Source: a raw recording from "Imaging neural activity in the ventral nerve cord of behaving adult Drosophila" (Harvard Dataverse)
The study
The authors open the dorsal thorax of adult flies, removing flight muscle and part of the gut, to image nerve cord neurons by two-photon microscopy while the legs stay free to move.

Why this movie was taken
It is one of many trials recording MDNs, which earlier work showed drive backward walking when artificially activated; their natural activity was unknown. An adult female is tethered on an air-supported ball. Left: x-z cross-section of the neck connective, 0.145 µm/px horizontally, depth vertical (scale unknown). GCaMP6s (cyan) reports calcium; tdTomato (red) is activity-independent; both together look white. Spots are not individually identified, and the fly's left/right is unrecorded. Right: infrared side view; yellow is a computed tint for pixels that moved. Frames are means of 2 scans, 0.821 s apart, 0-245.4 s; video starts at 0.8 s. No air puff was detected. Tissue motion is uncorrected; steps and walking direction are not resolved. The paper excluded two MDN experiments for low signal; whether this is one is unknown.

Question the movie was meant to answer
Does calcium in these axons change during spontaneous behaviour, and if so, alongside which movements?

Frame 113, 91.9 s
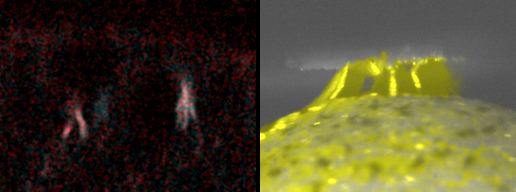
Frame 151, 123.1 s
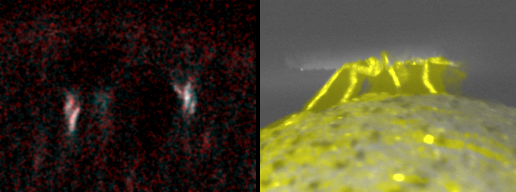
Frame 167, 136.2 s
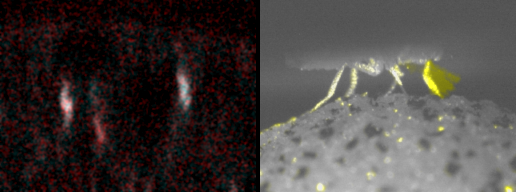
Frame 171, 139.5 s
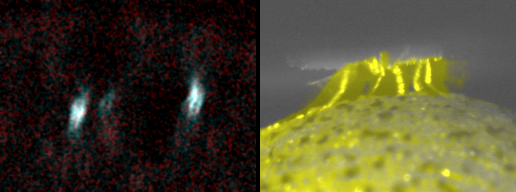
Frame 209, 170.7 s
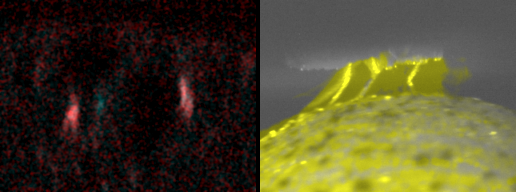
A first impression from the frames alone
MDN calcium climbs for nearly two seconds before a vigorous movement begins. Seen: with the ball almost still, both groups go from a slight tdTomato lean (136.2 s) through balance (137.1 s) to GCaMP6s-rich (137.9 s), before broad leg sweeps at 138.7 s. The groups barely shift during the rise, so displacement is a weak explanation. Known: MDN activation drives backward walking, so a rise before movement would suit a descending command. Inference: this could be preparation, a stop or reversal command, or a response to a small unseen leg movement. It is one event: the start from rest at 59.9 s lacked the signal, and one outer leg was sweeping at 136.2 s.

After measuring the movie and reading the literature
Backward-walking neurons brighten during one brief pause
Calcium in a fly's backward-walking command neurons did climb during one brief pause before it moved again, but only 4 of 10 longer pauses in four recordings showed a climb, so the signal does not reliably announce a start, and a link to stopping is suggestive only.

The deciding test, full-rate ball velocity and direction around each stop and start, cannot be run here: one snapshot per 0.82 s does not resolve direction. What follows is limited by that.

Moonwalker descending neurons drive backward walking when activated. Does their calcium climb before this fly launches into movement at about 138 s? In this one event, yes. The ratio goes from 0.58 on both sides at frame 166 to 1.20 and 1.38 at frame 169, then 1.39 and 1.50 as the legs sweep. The ball is still from 167 to 169. Green nearly doubles while red rises at most 30%, the axons hardly shift, and fixed regions agree. Two-scan averaging and display clipping could blur timing by about a frame and compress bright values, but would not create a rise over five frames on both sides. The event was picked from 300 frames by a reader, so it is not a sample.

The description needs one change: the ratio is already rising in the first still frame, so the rise begins about when the ball stops. An outer leg moves in 167 and slightly in 169.

It does not reliably announce a start. Only 4 of 10 rests of two or more frames show a rise within the rest, 1 of 5 in this movie. The change just before starts is positive in 4 of 10 longer rests (p=0.31). Counting all low-motion bouts it is 16 of 28 (p=0.014), but most are one frame long, so stop and start cannot be separated.

A link to stopping is suggestive. The ratio rises into 19 of 28 stops (p below 0.001), and one trial, 1335, jumps at a stop and stays several-fold high for about 15 s of standing. Against it: strict stops are 12 of 21, with a median of +0.03; longer rests without 1335 are 6 of 9 (p=0.11); 25 of 41 large rises occur with the ball moving throughout; and the higher ratio at rest, seen in all four trials, survives removal of slow drift only in 1335. Chance overlap with a frequent fluctuation remains a serious rival.

The source paper already reports MDNs active prior to backward ball rotations and leaves precedence unsettled. Its averages are aligned to calcium events; no passage I read treats stops or standing. Larval MDNs halt forward crawling through Pair1 and Pair1 arrests adult walking, which makes a stop-linked signal plausible, not shown. The outcome is a real calcium event with modest interest, two flies, and no established cause.

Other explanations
1. Chance overlap of a frequent fluctuation with a pause, about 30%. For: 16 large rises in 245 s, only 1 of 5 longer rests here rises. Against: the pooled stop effect at threshold 0.3.

2. Preparation or command for the coming movement (the first reader's reading; fits the source paper's result for backward rotation), about 20%. For: the ratio climbs through still frames and is highest in the first moving frame; pre-start change over all bouts +0.11, 16 of 28 positive, p=0.014 at threshold 0.3, and 31 of 54, p=0.004 at 0.5; in longer rests of the 2 May fly alone, p=0.03 (2 of 4 positive). Against: longer rests pooled, 4 of 10 positive, p=0.31; this fly 2 of 6, p=0.78. Starts after f11-14, f41-43 and f71-73 follow lower ratios. Direction at 138.7 s is unreadable.

3. Response to or command for the outer-leg movement in f167/f169, about 5-10%. For: the tint. Against: larger single-leg sweeps at f11-12, f35-36 and f71-73 accompany falling ratios.

4. Tissue motion or focus, under 5%. Against: red changes far less than green, background flat, position stable. Left-over concern: red on the right does rise 30%, and focus may differ at rest.

5. For the rest/moving comparison only: slow drift. The ratio trends over each trial (-0.55, -0.81, +0.70, -1.39 log units) and rests cluster in time; this accounts for much of that difference in three movies.

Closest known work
Nearest: PMC6197219 (opened, passages), from which this movie comes. Same: MDN activity before ball movement, both sides together. Differs: aligned to calcium events and backward rotation; stops and standing not treated in the passages read. Left as new: one rise seen through a pause, and a suggestive, unconfirmed link to stops.
PMC6097840 (opened, passages): larval MDNs excite Pair1 to halt forward crawling and A18b to reverse. Differs: larva.
PMC8298091 (opened, passages): activating Pair1 arrests forward walking in adults. Differs: no MDN recordings in the passages read.
PMC11446846 (opened, passages): MDN as a backward-walk neuron coactivated with halt neurons. Differs: activation.
PMC9605690 (opened, passages): a very small fraction of descending neurons encode resting. Differs: not tied to MDN in the passages read.
PMC13001486 (opened, passages): synchronous MDN firing needed to initiate backward walking. Differs: evoked activity.
PMC7710706 (opened, passages): MDN target circuits. Differs: no spontaneous MDN activity in the passages read.
PMC10076225, PMC12778575: search hits, not opened.

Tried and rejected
- Reading the direction of the 138.7 s movement from ball texture: not possible, 169->170 does not match above the null. The claim needs this test and it could not be run.
- A general ramp before starts: not supported in longer rests pooled (4 of 10, p=0.31).
- Ball motion around large rises dips in every movie, but beats the null in only 1 of 4 (p 0.01; others 0.20, 0.27, 0.41).
- Higher ratio at rest as a general result: after detrending it survives in 1 of 4 movies.
- Motion, focus and saturation as the cause of this event: rejected.
- Stop/start tests across thresholds are not corrected for multiplicity, and bouts from two flies are not independent.

